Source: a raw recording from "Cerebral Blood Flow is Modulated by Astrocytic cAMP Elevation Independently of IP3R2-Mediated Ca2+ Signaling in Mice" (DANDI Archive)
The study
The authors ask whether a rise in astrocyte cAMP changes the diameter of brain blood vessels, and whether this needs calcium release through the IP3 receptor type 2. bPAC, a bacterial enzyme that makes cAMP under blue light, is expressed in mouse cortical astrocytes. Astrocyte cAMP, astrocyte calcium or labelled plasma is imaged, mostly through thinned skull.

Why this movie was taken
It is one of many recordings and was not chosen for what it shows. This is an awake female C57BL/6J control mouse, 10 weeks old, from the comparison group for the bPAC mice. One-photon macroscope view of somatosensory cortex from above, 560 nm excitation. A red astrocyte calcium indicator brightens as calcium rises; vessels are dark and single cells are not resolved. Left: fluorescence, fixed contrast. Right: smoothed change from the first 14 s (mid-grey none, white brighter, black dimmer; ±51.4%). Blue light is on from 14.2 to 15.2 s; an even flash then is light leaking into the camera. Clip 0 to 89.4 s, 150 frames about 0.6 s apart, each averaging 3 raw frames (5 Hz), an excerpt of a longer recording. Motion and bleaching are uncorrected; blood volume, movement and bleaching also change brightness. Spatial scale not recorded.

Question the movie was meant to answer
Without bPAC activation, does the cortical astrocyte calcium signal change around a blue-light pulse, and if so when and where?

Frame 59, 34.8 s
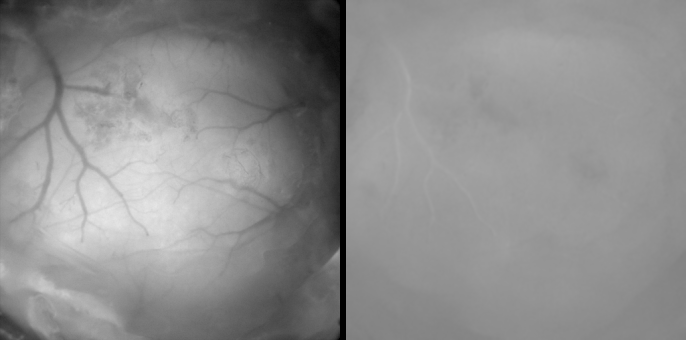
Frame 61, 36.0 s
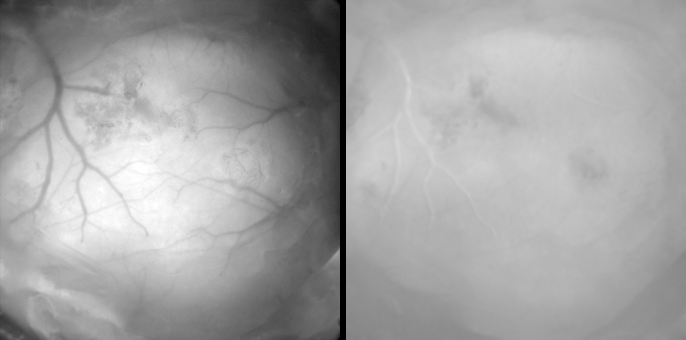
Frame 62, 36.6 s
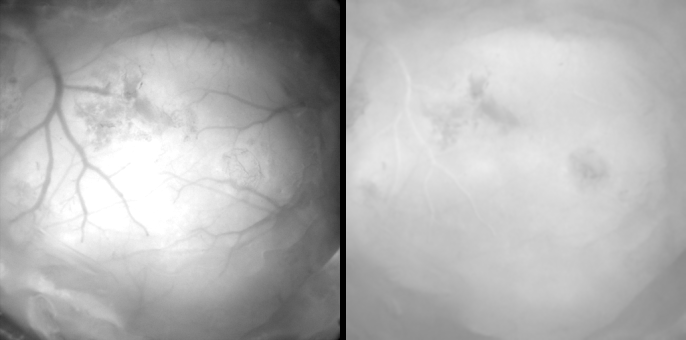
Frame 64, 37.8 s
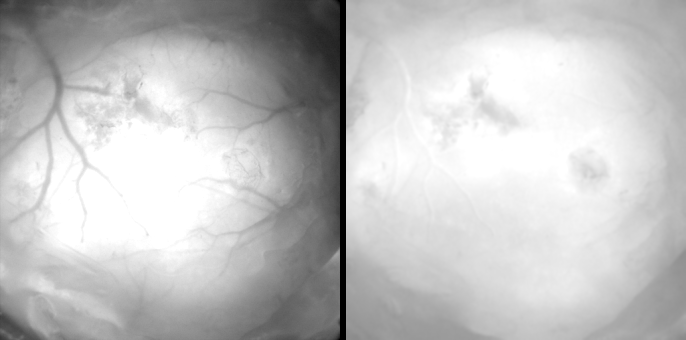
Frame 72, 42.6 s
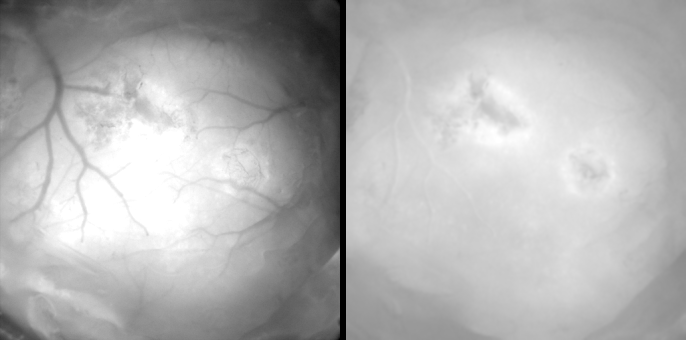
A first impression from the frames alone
Tissue around both low-response patches is slow in both directions, beyond the visible surface texture. Seen: early in each rise the dark zone is a broad, soft blot, clearest at 61.2 s, where the textured patch is a smooth disc and the mottled area has diffuse shade around it. By 63.6 s the dark zone shrinks toward the fine surface texture. Late in the first event (40.8 to 43.8 s) the surroundings of these patches are bright rims that decline about a second late. Established: a static cover scales or dilutes a signal but does not delay it. Inference: a border population of astrocytes may rise late and fall late, through reactive change, altered noradrenaline access, stronger indicator buffering or slower clearance. A locally different blood response could imitate this.

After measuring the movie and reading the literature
Damaged-looking cortex patches lag in astrocyte signals
In one awake mouse, two abnormal-looking patches of brain surface and the tissue around them followed the rest of the cortex by about 0.04 to 0.3 seconds in all six spontaneous brightness events of an astrocyte calcium indicator, most clearly in the largest, but a blood-volume effect could not be tested and may be the cause.

What decides the cause could not be tested: the movie has no blood-volume or control channel, and the patches have no histology. What follows is about timing.

Two brightness events sweep this window, peaking near 38-40 s and 63 s. A mottled area and a textured patch respond less. The first reader proposed a border of altered astrocytes around them that rises and falls late.

A small lag is there. Fitting whole events, the ring 18-34 px from each patch follows cortex 45-65 px away by 0.04-0.30 s in 12 of 12 patch-events from one mouse; in 8 of 12 no sham centre is as large, and in one (textured patch, event 2) 10 of 36 shams are. Unclipped pixels and the unsmoothed panel agree; motion is at most 0.3 px. Averaging three raw frames cannot make one region late, but most lags are below one frame.

The stronger claims do not hold. 'Slow in both directions' is clear only in event 1 (half-rise +0.12-0.13 s, half-fall +0.50-0.61 s); falls are late in 10 of 12 patch-events and slightly early in the other two. With rise and fall fitted apart, 1 of 10 patch-events beats every sham in both. With a farther reference, the mottled patch's event 2 fall shows no lag and one textured-patch rise turns early. There is no separate border: the core lags as much or more. The shrinking blot at 61.2-63.6 s is mostly carry-over from event 1.

In another window one textured patch lags in 4 of 4 events, but a ringed spot beside it lags in 0 of 4, and a bright zone in a bPAC mouse does not lag in one event. So this concerns three patches in two windows, not damaged cortex in general.

Uneven blood dimming is my leading inference, about 55%. Vessel darkness changes during the events, and vascular change alters calcium-insensitive fluorescence unevenly in awake cortex (PMC12119086). Against it, the event 1 difference (3.4-5.2% dF/F) exceeds the 1% reported there at locomotion onset. Truly slow astrocytes, about 30%, fit the consistent sign but not the fall lag's change within 25 s.

The record does not mention this; the paper was not found. Papers opened show gliosis at injection sites and shorter transients after stroke. No matching report was found in ten searches, which is not proof of novelty.

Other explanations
1. Truly slower astrocyte calcium (reactive change, noradrenaline access, buffering, clearance). About 30%. For: positive lag in 12 of 12 patch-events in one mouse and 4 of 4 at one patch in another window; a shift fits rise and fall together. Against: the half-fall lag drops from 0.5-0.6 s to 0.05-0.11 s between events 25 s apart and reverses in a small event, which a fixed defect would not readily predict; the ringed spot lags in 0 of 4. Fall time does not follow baseline brightness in the main movie (rho 0.02, -0.05), weak evidence against indicator level.
2. Field-wide timing gradient or area boundary on which patches happen to lie. About 12%. For: broad gradients, and one curved zone joins both patches in event 1. Against: sham centres, position regression, though shams are not independent.
3. Clipping, motion, smoothing, averaging. About 3%. Against: unclipped and unsmoothed pixels, shift at most 0.3 px.
A static cover explains the core's lower amplitude but not a lag (established).

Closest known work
Nearest opened: PMC12119086. Same: vascular changes reshape fluorescence unevenly in awake cortex. Differs: GFP in neurons, no damaged patches, no astrocytes. Left as new: a measured local lag around surface patches in an astrocyte-indicator recording, cause unknown.
PMC10944330 (opened): AAV8 injection causes astrocyte reaction near injection sites. Differs: histology, no calcium timing; our patches are not documented as injection sites.
PMC11633488 (opened): after stroke, astrocyte calcium transients in awake mice are smaller and shorter. Differs: single cells, duration reduced, the opposite direction to a slow fall.
PMC9352348 (opened): reactive astrocytes in an Alzheimer's model; both raised and lowered signalling reported. No border delay in passages read.
PMC6981284 (opened): noradrenaline drives astrocyte calcium. No local delay in passages read.
PMC10487464 (opened): thinned-skull macroscope imaging of awake somatosensory cortex. Differs: labelled plasma, not astrocyte calcium.
PMC4228853 (opened): words sought did not occur; not used.

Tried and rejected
Separate slow rim: rejected, core lags as much or more. Shrinking blot: mostly gone after rebasing. Clipping: 22% of main-field pixels clip at some point, but unclipped pixels keep the lag. Smoothing of the right panel: left panel agrees. 3-frame averaging acts equally on all pixels, so it cannot create a regional lag (inference), but lags are below the 0.6 s frame except some falls and rest on interpolation. The excerpt limits how many events can be counted. Motion: at most 0.3 px. Baseline brightness: no clear relation in the main movie. Peak height against fall time: sign varies (rho +0.26, -0.17, -0.35, +0.22, -0.21, -0.50). Fall maps of the main movie's two events agree weakly (rho 0.30), and the small event's fall map disagrees with the rest (-0.30 to 0.11). Vessel profiles are rough because two of three segments lie on a steep background. One script stopped with an error and was rerun; one left rec_16130033's patch untested because of clipping in an earlier event, and was rerun with event-specific masks.

